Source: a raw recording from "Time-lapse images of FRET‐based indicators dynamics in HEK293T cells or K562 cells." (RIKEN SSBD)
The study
Clustered protocadherins are cell-surface adhesion proteins involved in neuronal self-recognition. Two separately transfected populations of live human HEK293T cells were mixed and imaged 24 h later on an Olympus FV1000 confocal. The collection compares original with optimized linkers, and matched with mismatched protocadherin pairs.

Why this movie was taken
It is one of several recordings of a matched pair with optimized linkers. Both populations express a mouse γB2 chimera with EC2-EC3 from γA3, lacking the intracellular domain; one carries the donor mTurquoise2 in EC1, the other the acceptor Venus in EC5. Top panel, cyan: donor (405 nm excitation). Bottom, yellow: acceptor excited directly at 515 nm, not a FRET channel. Both show the same 27.6 x 7.2 µm field at a cell-cell contact, one plane, 60x. 60 frames, about 1.03 s apart, 0 to 60.8 s. Between frames 10 (9.3 s) and 11 (10.4 s) a brief full-power 515 nm pulse was aimed at an undrawn 2.8 µm circle, centred about 79% from the left and 46% from the top of each panel. In this assay, donor brightening there would indicate FRET. Lightly smoothed, enlarged 3x (0.046 µm per pixel); fixed linear contrast per channel; no drift or fading correction; brightest acceptor pixels saturate. No clock or scale bar; temperature unknown.

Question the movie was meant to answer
How do donor and acceptor signals at the contact, inside and outside the targeted circle, compare before and after the pulse?

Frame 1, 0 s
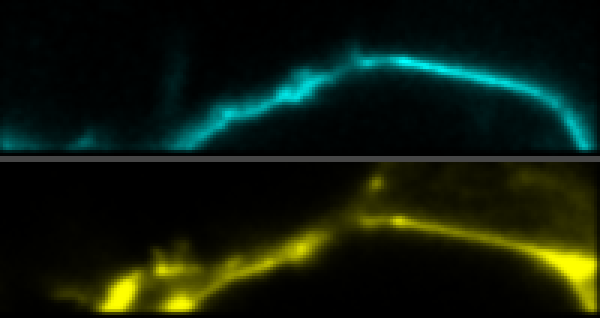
Two HEK293T cells meet here, and the matched protocadherins on their surfaces can bind across the gap. Known structures of clustered protocadherins show EC1-EC4 pairing antiparallel in trans, EC2 facing EC3 and EC1 facing EC4. That should bring mTurquoise2 in EC1 of one cell near Venus in EC5 of the other. Excited donor could then pass energy to Venus and emit less itself. The pulse will destroy Venus locally, so quenched donor should brighten there.

Before the pulse, both proteins line the same arched contact, thin and smooth along the targeted stretch and thicker and more irregular on the other flank, perhaps where membranes ruffle or tilt. This enrichment fits trans-binding, but overlap at this resolution cannot show molecular proximity, and some molecules may be unpaired.

The Venus-expressing cell probably lies above the arch, where faint acceptor haze suggests an intracellular pool, with the donor cell beneath. Venus also fills a bright, partly saturated mass beyond the target and patches at the far flank without matching donor, so it is in local excess, perhaps in folds or vesicles. A separate Venus spot above the contact could be a vesicle or membrane fold. These frames set the baseline; quenching cannot yet be judged.

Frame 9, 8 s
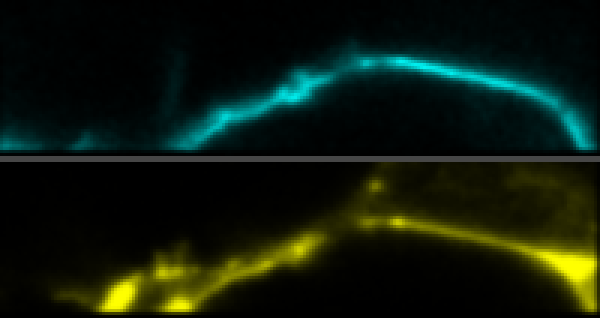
The protocadherin contact holds steady over these 8 s, before the pulse. mTurquoise2 and Venus keep lining the same arch, and the thin, smooth stretch to be targeted does not shift. The membranes of the two cells therefore stay apposed there, as expected if trans-bound protocadherins hold them together, though stillness alone does not prove binding. Nor does it show that the molecules are immobile, since balanced exchange along the membrane would look the same.

Venus slowly fades by about 6-9%, both in the stretch to be targeted and on the irregular far flank, while mTurquoise2 stays within about 2% of its starting level. A loss shared across the contact is best explained by mild bleaching from the imaging light. The far flank's Venus-rich protrusions also change slightly in outline, probably from small membrane movements. The Venus spot above the arch shifts by only a fraction of a micrometre, too little to tell a vesicle from a fold.

This makes a usable baseline: an abrupt donor rise confined to the target after the pulse would stand out from ordinary membrane motion and slow Venus fading.

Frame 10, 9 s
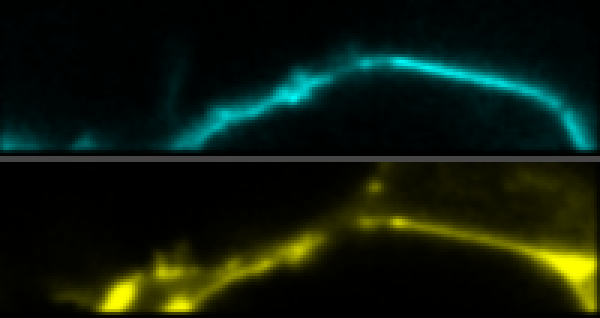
The contact did not visibly change over this last second before the pulse. Donor and Venus-bearing protocadherins still line the same thin stretch in and around the target at much the same level, so any bound and unbound molecules there appear to be near a steady state on this timescale. The Venus-rich mass beside the target is also unchanged.

The largest difference lies outside the target, where mTurquoise2 shifts slightly within the irregular knot on the far flank. This is no bigger than frame-to-frame flicker, and could be small membrane movement or noise. It does show how much the donor signal varies without any loss of Venus: a real release from quenching should exceed this, appear abruptly, and coincide with Venus loss in the target. Whether the donor is quenched here remains untested until the next frame.

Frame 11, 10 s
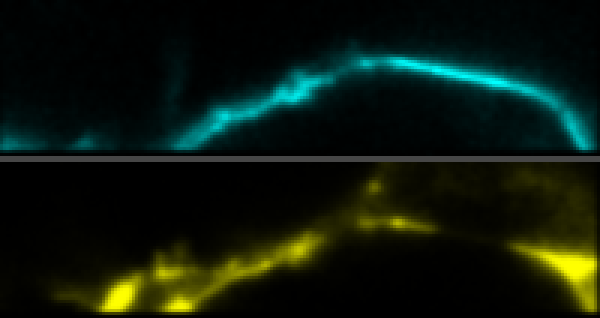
The pulse destroys Venus in the targeted stretch, and mTurquoise2 in the apposing membrane brightens there at once. The acceptor line falls to about 12% of its earlier level between two surviving ends, while the donor rises about 13% along the same stretch and stays continuous, so the membrane has not pulled away. The irregular far flank keeps most of its Venus and shows no donor rise. The Venus haze above the target falls too, to under half, supporting an internal pool in an acceptor cell on that side.

This is what release from FRET predicts. Because the two fluorophores were made in different cells, some γB2/γA3 chimeras probably hold them within about 10 nm across the gap, as antiparallel EC1-EC4 binding would. The rise is modest, as expected if many donors are unpaired or only partly quenched. Venus photoconversion, or photoactivation of the donor itself as reported for other cyan proteins (PMC3072413), could add to it. In two mismatched recordings of the same collection, however, a similar Venus loss brought only a 2-4% donor rise, so these are unlikely to explain it all.

The Venus gap, about 3.6 µm, is wider than the circle, perhaps from beam spread or early diffusion. Unbleached Venus has not refilled it within this first second.

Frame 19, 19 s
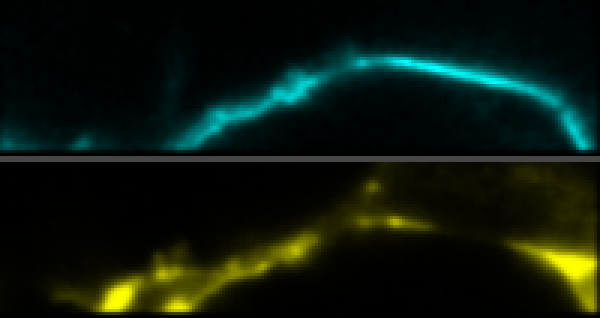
The contact holds its bleached state for the next 9 s. Venus in the targeted stretch stays near 12% of its earlier level, and the edges of the gap stay about where they were, while mTurquoise2 there remains about 12% above its pre-pulse level. Surviving Venus chimeras on either side, including the rich reserve next to the target, are therefore hardly moving in. The Venus haze above the target, by contrast, recovers slightly, from just under 40% to nearly half of its earlier level, so some internal Venus probably moves in while contact Venus does not. A freely diffusing membrane protein would probably have blurred the contact gap by now, so most Venus chimeras there are probably held in place.

The extracellular domains are a plausible anchor: a related protocadherin, γB4, lacking its intracellular domain forms ordered zigzag arrays between cells (PMC11830823). Yet the Venus gap in a mismatched recording also stays nearly empty, so matched trans-binding may not be required.

The sustained donor signal fits donors still paired with destroyed acceptors, with little exchange for fresh ones. A stable photoproduct would also persist. On the far flank, Venus dims slightly, probably from imaging light, without a donor rise.

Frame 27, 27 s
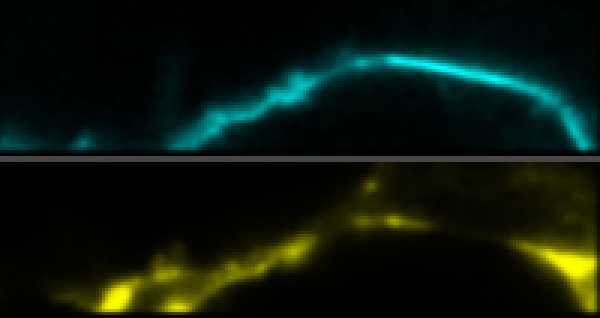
The mTurquoise2-expressing cell probably moves a small donor-bearing vesicle or membrane fold just inside the contact. A bump first shows against the inner face of its membrane at about 21 s, alongside the Venus-rich mass and outside the target. By 22 s there is a separate faint spot, which moves about 0.7 µm along the arch toward the target by 24-25 s and then turns back. By 27 s only a bump beside the membrane remains, about where the first one appeared. The spot has no clear Venus counterpart, and its position supports the donor cell lying below. Leaving and returning to one place would suit a fold or tubule swinging through the focal plane, although an endosome or secretory carrier could look similar. Neither budding nor fusion can be established. Another faint donor haze begins beneath the target's opposite side by 26-27 s.

At the contact itself, little changes. Some 17 s after the pulse, Venus has still not visibly refilled the gap and mTurquoise2 there remains bright, strengthening the case that most Venus chimeras are held in place. Any such vesicle traffic is too slight to alter the donor line visibly.

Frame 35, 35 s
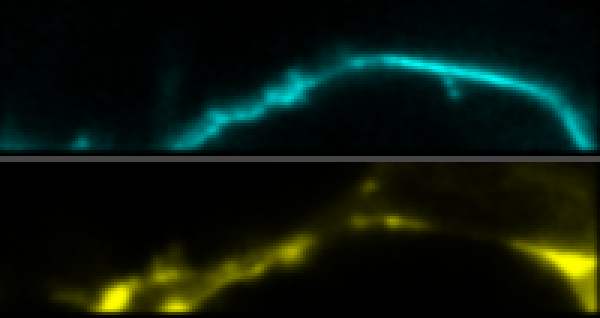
The donor cell shows a thin membrane projection reaching inward from the contact. At 27 s there is only a faint donor haze beneath the targeted stretch, toward the side away from the Venus-rich mass. By 29 s it has sharpened into a separate spot about 0.8 µm inside the membrane, and at 30 s a stub joins that spot to the arch. By 35 s the projection is about 1 µm long, bent, with a slightly brighter tip, still connected. Because the tip appears before the link, a tubule or fold tilting into the focal plane, or a vesicle docking, fits at least as well as growth outward from the contact. A finger pushed in by the Venus cell would look similar. The projection shows no Venus, but this is weak evidence, because Venus in the membrane opposite was bleached and could have been drawn in unseen. No link to the earlier donor spot is visible.

At the foot of the arch, the donor membrane also bulges inward by about 0.5 µm at 30-32 s and is back by 33 s.

About 25 s after the pulse, Venus still has not visibly refilled the gap and mTurquoise2 there remains bright, so Venus at the contact stays largely locked even as the donor membrane locally deforms.

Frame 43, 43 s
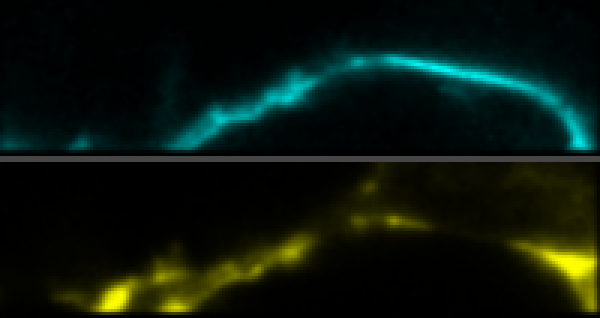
The donor-cell tubule beneath the target loses its clear form within about 7 s. It stays attached and nearly 1 µm long at 36 s, straightens by 38 s, and by 40 s is only a little shorter and bent the other way. At 41 s its tip stands out as a compact spot while the neck joining it to the contact has dimmed, and by 43 s the remaining patch has blurred out along the arch. The tubule may be tilting out of focus, or the membrane may be retracting. Scission is possible, but no vesicle is seen leaving. Because similar haze and a detached spot preceded the tubule, a fold passing through the plane seems at least as likely as active inward pulling.

At the foot of the arch, alongside the Venus-rich mass, the donor membrane flicks inward by up to about 0.5 µm at 38 s and 40 s, and less at 43 s, while Venus there barely shifts. In the target, some 33 s after the pulse, the Venus gap persists and mTurquoise2 remains above its pre-pulse level, having faded slightly with the rest of the donor line. The Venus chimeras still show little exchange, despite this movement of the membrane around them.

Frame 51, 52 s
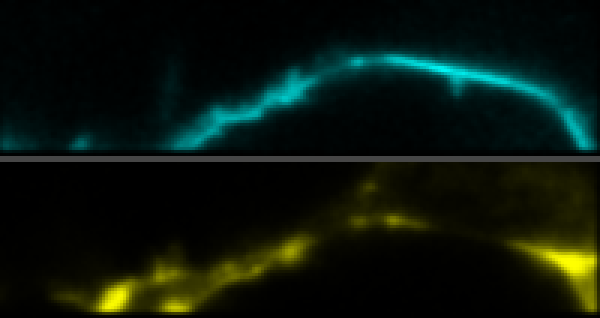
The donor cell again shows an inward projection at the targeted stretch, about where the earlier tubule faded. From 44 s the donor haze there sharpens into a spot just beneath the membrane. A faint link shows at 47 s and weakens at 48 s, then by 50 s a bent stub clearly joins the contact. By 52 s it stands nearly straight inward, somewhat under 1 µm long. Recurrence at one site suggests a single lasting tubule or fold that tilts through the focal plane, making full retraction of the earlier one less likely. Renewed pulling, or a vesicle docking there, could look similar.

Beside the Venus-rich mass, the donor membrane swings back outward a few tenths of a micrometre, reversing its earlier inward bend, while Venus there barely moves. The cell edge therefore fluctuates.

About 41 s after the pulse, Venus has still not visibly refilled the gap, and mTurquoise2 stays bright and continuous. Most chimeras probably remain held in place, although a Venus photoproduct contributing to the donor signal is not excluded.

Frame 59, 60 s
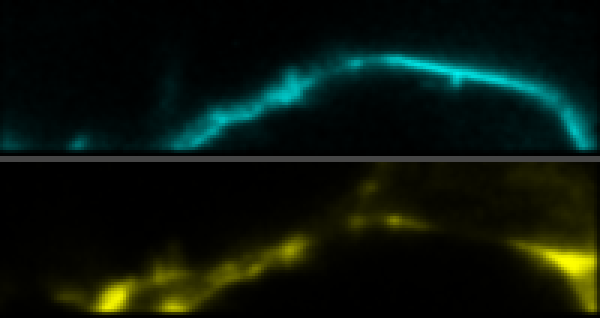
The donor cell's projection shortens to about half its length but stays rooted at the same point in the targeted stretch. It stands clear of the membrane at 53 s, fades to a short, faint bump by 55 s, then sharpens into a stub by 57 s and keeps that form. A faint donor patch appears beside it by 59 s, on the side away from the Venus-rich mass. A lasting fold or tubule whose tip moves through the focal plane explains this most simply. Partial retraction is possible, and the patch could be its displaced tip or a separate vesicle.

About 50 s after the pulse, the Venus gap is still open. mTurquoise2 across it has faded to only about 4% above its pre-pulse level, but donor outside the target has faded by about 13%, so the local excess persists. Most Venus chimeras at this contact are therefore probably immobile on this timescale. The outer flank has by now lost about 40% of its Venus, mostly to slow bleaching by the imaging light, without an obvious donor rise; donor fading there could mask a small one. The local brightening still fits trans FRET between paired chimeras.

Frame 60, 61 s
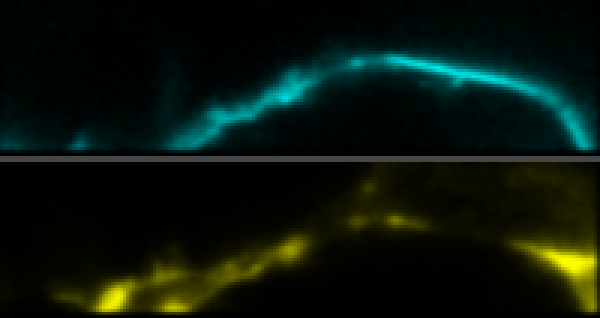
The contact does not visibly change in this last second. The donor cell's projection stays rooted at the same point but looks dimmer and more diffuse, and the faint patch beside it persists. This is no larger than its earlier flicker, so a fold or tubule drifting slightly in focus is enough to explain it.

The recording therefore ends about 51 s after the pulse with Venus still missing from the targeted stretch, though Venus remains on both sides. mTurquoise2 there is continuous and still brighter relative to the rest of the contact, although general fading has brought it to within a few percent of its pre-pulse level. The abrupt donor rise that coincided with Venus loss fits trans FRET between matched chimeras. The lack of visible refilling suggests that most Venus chimeras are held in place, but matched trans-binding is not shown to be the anchor, since a mismatched contact in the same collection also refilled little. The movie cannot say what fraction of donors is paired, and a small contribution from a photoproduct is still not excluded.

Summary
Two HEK293T cells meet along an arched contact lined by matched γB2/γA3 chimeras. Antiparallel trans-binding, known from other protocadherin structures (PMC5106212), should bring EC1 mTurquoise2 near EC5 Venus of the opposite cell, so excited donor loses energy to acceptor. From 0 to 9.3 s the contact was steady apart from slow Venus fading. By 10.4 s, just after the pulse, Venus in the targeted stretch had fallen to about 12% and mTurquoise2 there had brightened by about 13%, while its line stayed continuous. The simplest reading is that donors were released from quenching by Venus on the apposed cell. Through 60.8 s Venus did not visibly refill the contact, despite Venus on both sides, although the haze inside the acceptor cell partly recovered. Most contact Venus is therefore probably held in place, perhaps by extracellular contacts. The donor membrane still moved: a spot left and returned to one place at 21-27 s, and a projection beneath the target appeared as a spot by 29 s, was attached from 30 s, blurred by 43 s and was attached again by 50 s.

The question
Inside the circle, donor was steady up to 9.3 s; at 10.4 s Venus dropped sharply and donor rose. The donor then faded to about 3% above its pre-pulse level by 60.8 s, but the rest of the donor line faded more, so the local excess persisted. Outside, the irregular far flank showed no donor rise at the pulse; it lost about 40% of its Venus by the end, mostly to slow bleaching, with no obvious donor rise. The Venus gap, roughly 3.6 µm wide, exceeded the circle. The 9.3 and 10.4 s frames are the key evidence for trans FRET between the matched chimeras. Two other matched recordings rose by 11% and 20%, while two mismatched ones with similar Venus loss rose by only 2-4% (about 6% relative to neighbouring donor). Venus photoproduct or donor photoactivation (PMC3072413) is thus unlikely to explain the whole rise, though a small share remains possible and one mismatched contact was poorly aligned. The rise corresponds to an apparent FRET efficiency near 12%, averaged over paired and unpaired donors; the paired fraction cannot be measured.

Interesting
1. The Venus gap stays open for about 50 s without the intracellular domain, while haze in the same cell partly refills. Ordered arrays of γB4 lacking this domain (PMC11830823) make extracellular assembly plausible. I am fairly confident of low exchange, less so of its cause, because a mismatched contact also refilled little. Compare recovery at contact-free membrane, and with cis- or trans-interface mutants, over several minutes.

2. The donor cell shows an inward projection repeatedly at one site in the target. Its tip twice appears before its link to the membrane, favouring a lasting fold or tubule tilting through focus, or a docking vesicle, over simple outgrowth; a finger from the Venus cell is possible. Its recurrence is clear, its identity is not, and a link to the pulse is untested. Use z-stacks, a membrane dye, unpulsed contacts, and actin or dynamin inhibitors.

3. Venus forms a bright mass beside the target, and patches on the far flank, without matching donor. This could be unpaired excess in folds or vesicles. The mismatch is clear, but its cause is uncertain. Surface-only labelling would separate exposed from internal protein, and bleaching the mass would test whether it exchanges with the contact.

